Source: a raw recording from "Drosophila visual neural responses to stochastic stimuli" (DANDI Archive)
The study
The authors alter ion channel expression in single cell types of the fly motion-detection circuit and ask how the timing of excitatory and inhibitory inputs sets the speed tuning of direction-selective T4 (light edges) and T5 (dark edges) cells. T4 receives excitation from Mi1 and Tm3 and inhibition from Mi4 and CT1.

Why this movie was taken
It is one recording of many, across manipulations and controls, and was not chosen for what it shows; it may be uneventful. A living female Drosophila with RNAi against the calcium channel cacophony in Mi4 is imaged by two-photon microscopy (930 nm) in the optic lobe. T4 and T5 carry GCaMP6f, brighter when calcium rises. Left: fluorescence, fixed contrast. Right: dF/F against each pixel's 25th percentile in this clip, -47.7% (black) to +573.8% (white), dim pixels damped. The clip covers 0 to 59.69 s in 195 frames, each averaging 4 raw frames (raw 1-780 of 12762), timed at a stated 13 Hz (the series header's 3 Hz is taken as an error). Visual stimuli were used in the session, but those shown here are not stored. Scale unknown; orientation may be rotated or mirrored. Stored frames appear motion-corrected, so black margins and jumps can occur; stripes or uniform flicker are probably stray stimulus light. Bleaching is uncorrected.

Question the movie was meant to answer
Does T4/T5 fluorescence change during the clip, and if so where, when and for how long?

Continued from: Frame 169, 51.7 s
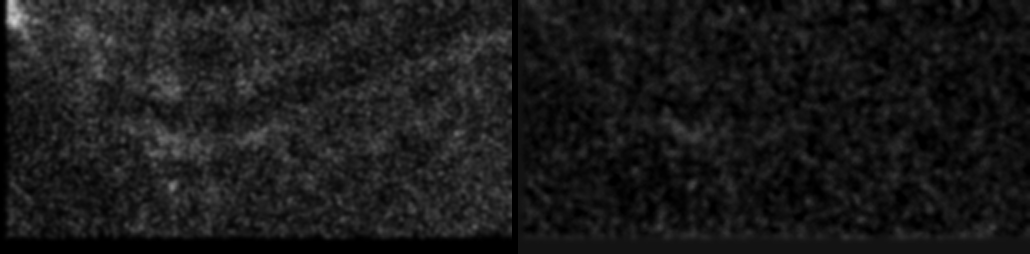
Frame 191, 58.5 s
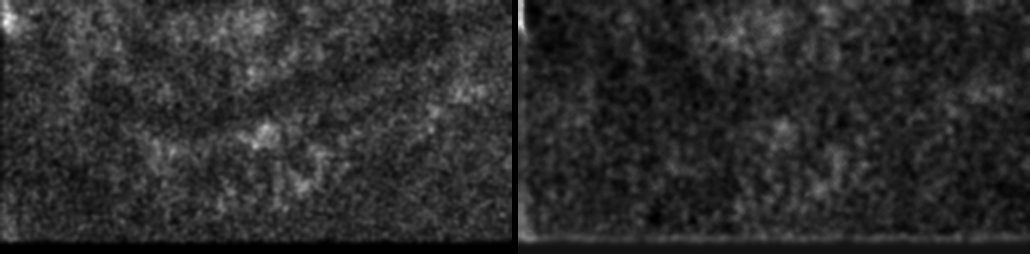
T4/T5 neurites stay at rest through about 56.6 s, then begin a sixth response that again travels away from the corner structure as the even background light rises, so a light edge is likely. The slight middle-band rise at 51.7 s is gone by 52.9 s, so it was not the start of a response.

At 57.2 s calcium is high in a compact cluster of the middle band and in thin processes below it, probably axons or branches of co-active cells, with a patch in the band near the field's edge closer to the corner structure. Over the next second the lead passes to puncta farther along the middle band and to puncta below it, while the edge-band patch also shifts outward. By 58.5 s the first cluster is much weaker. This step-by-step advance matches motion across retinotopic columns, and the sites resemble those of the first response at 8-9 s.

The middle band therefore does respond during outward travel here, although it stayed silent in the third response. Either its selectivity is looser for light edges, or this edge moves along a different axis. A weak rise also begins far along the lower band, above the even rise in stray light. None of this identifies an effect of the Mi4 knockdown.

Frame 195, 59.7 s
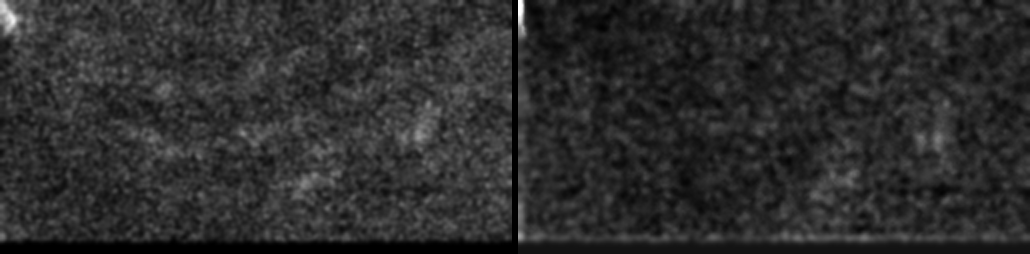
T4/T5 neurites pass the sixth response to one weak site far along the lower band as the clip ends. The mid-field punctum of the middle band stays put, holds through 59.1 s, falls by about half at 59.4 s and is near rest at 59.7 s, while the patch in the band near the field's edge fades over the same few hundred milliseconds. This fits calcium clearance and GCaMP6f decay after drive ends.

Far along the lower band, calcium rises from 58.8 s and is strongest at 59.4-59.7 s, while the processes below the middle band keep a faint trace. The mid-field punctum hardly moves, so tissue drift explains this poorly. The order, mid-field puncta first and the far cluster about a second later, repeats the first response roughly 49 s earlier, only weaker. The outward handover therefore continues, and a repeated stimulus is the likeliest reason.

The clip ends before this site recovers. Across the minute, T4/T5 still give brief, local, often sequential responses despite Mi4 knockdown, and bands often take turns with direction. Any change in tuning needs stimulus records and matched controls.

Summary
T4 and T5 cells compare light at neighbouring points of the eye. In other work, T4 combines Mi1 and Tm3 excitation with Mi4 and CT1 inhibition, T5 receives its columnar inhibition from CT1 (PMC6338461), and T4/T5 axons sort into four lobula plate layers by preferred direction (PMC6361130). Here, GCaMP6f reports calcium rising in small groups of T4/T5 neurites, often in sequence, then returning to rest. The active neurites form about four parallel curved bands, probably those layers.

Two waves travel away from the bright corner structure between about 8 and 15 s, and another follows at 22.8-26 s. From 32.3 s, outward activity in the lower band overlaps with, then gives way to, backward travel in the middle band and its oblique continuation, which rests by about 39.4 s. The middle band and the band above it carry another backward wave at 46.5-50 s. A weaker outward response from 56.9 s is unfinished at 59.7 s.

Stray light rises evenly during the first, third and fifth episodes, stays high or low between them, and falls during the second and fourth. Moving light edges, then dark edges, are therefore the likely drive, with T4 probably leading in the former and T5 in the latter. Recordings from other flies, including two unmanipulated Mi1-driver flies, have response bursts at similar times. In this fly the response from 56.9 s resembles the first one about 49 s earlier, so a shared, repeating stimulus is likely.

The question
Yes, T4/T5 fluorescence changes, and the movie answers where, when and for how long clearly. Local calcium rises fill five episodes, at about 8-15, 22.8-26, 32.3-39, 46.2-50.5 and 56.9-59.7 s, in the lower and middle bands, the two bands beyond them and sites at the field border. Faint fixed sites linger to about 28 and 52 s after the two falling-light episodes, and a similar one appears at 1-4 s. Sites are usually above half their peak for about 0.6 s, and three quarters for no more than about 1.2 s, but one lasts about 4 s. The frames at 12.0 and 37.5 s show active neurites, those at 7.4 and 30.2 s show rest.

At 14-20 and 40-46 s the whole field reads near +100% dF/F, but evenly. That is stray light, not calcium, and no local site responds to it. Focus changes limit only the faintest signals. Exact stimulus tuning and the Mi4 knockdown's effect are not answered.

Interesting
First, the lower and middle bands exchange roles between the two falling-light sweeps: the lower band responds outward at 23.7-25.5 s with the middle band silent, and the middle band backward at 46.5-48.3 s with the lower band nearly silent. This suggests layers with opposite preferred directions and surviving selectivity, probably in T5. Confidence is fairly high for the exchange, moderate for the cause. Known directions and a layer marker would test it.

Second, during rising light the middle band is less exclusive. It responds most strongly backward at 34.2-36 s, but also during outward sweeps at 8-9, 12.3-12.9 and 57-59 s. Weaker Mi4 inhibition could loosen T4 selectivity, but edges moving along another axis would look the same. Confidence in the cause is low. Repeating light and dark edges in matched directions, with and without the RNAi in the same driver, would separate these.

Third, the oblique strand's compact site stays above half its peak from 34.8 to 38.8 s, and the far cluster for over a second near 10 s. Two edges in turn, overlapping terminals or reduced inhibition could cause this. Across the whole field, however, responses are not longer here than in the two Mi1-driver recordings (typical half-peak duration 0.6 s against about 0.9 s). The planes and brightness differ, so this does not exclude a knockdown effect, but it gives no sign of generally prolonged responses.

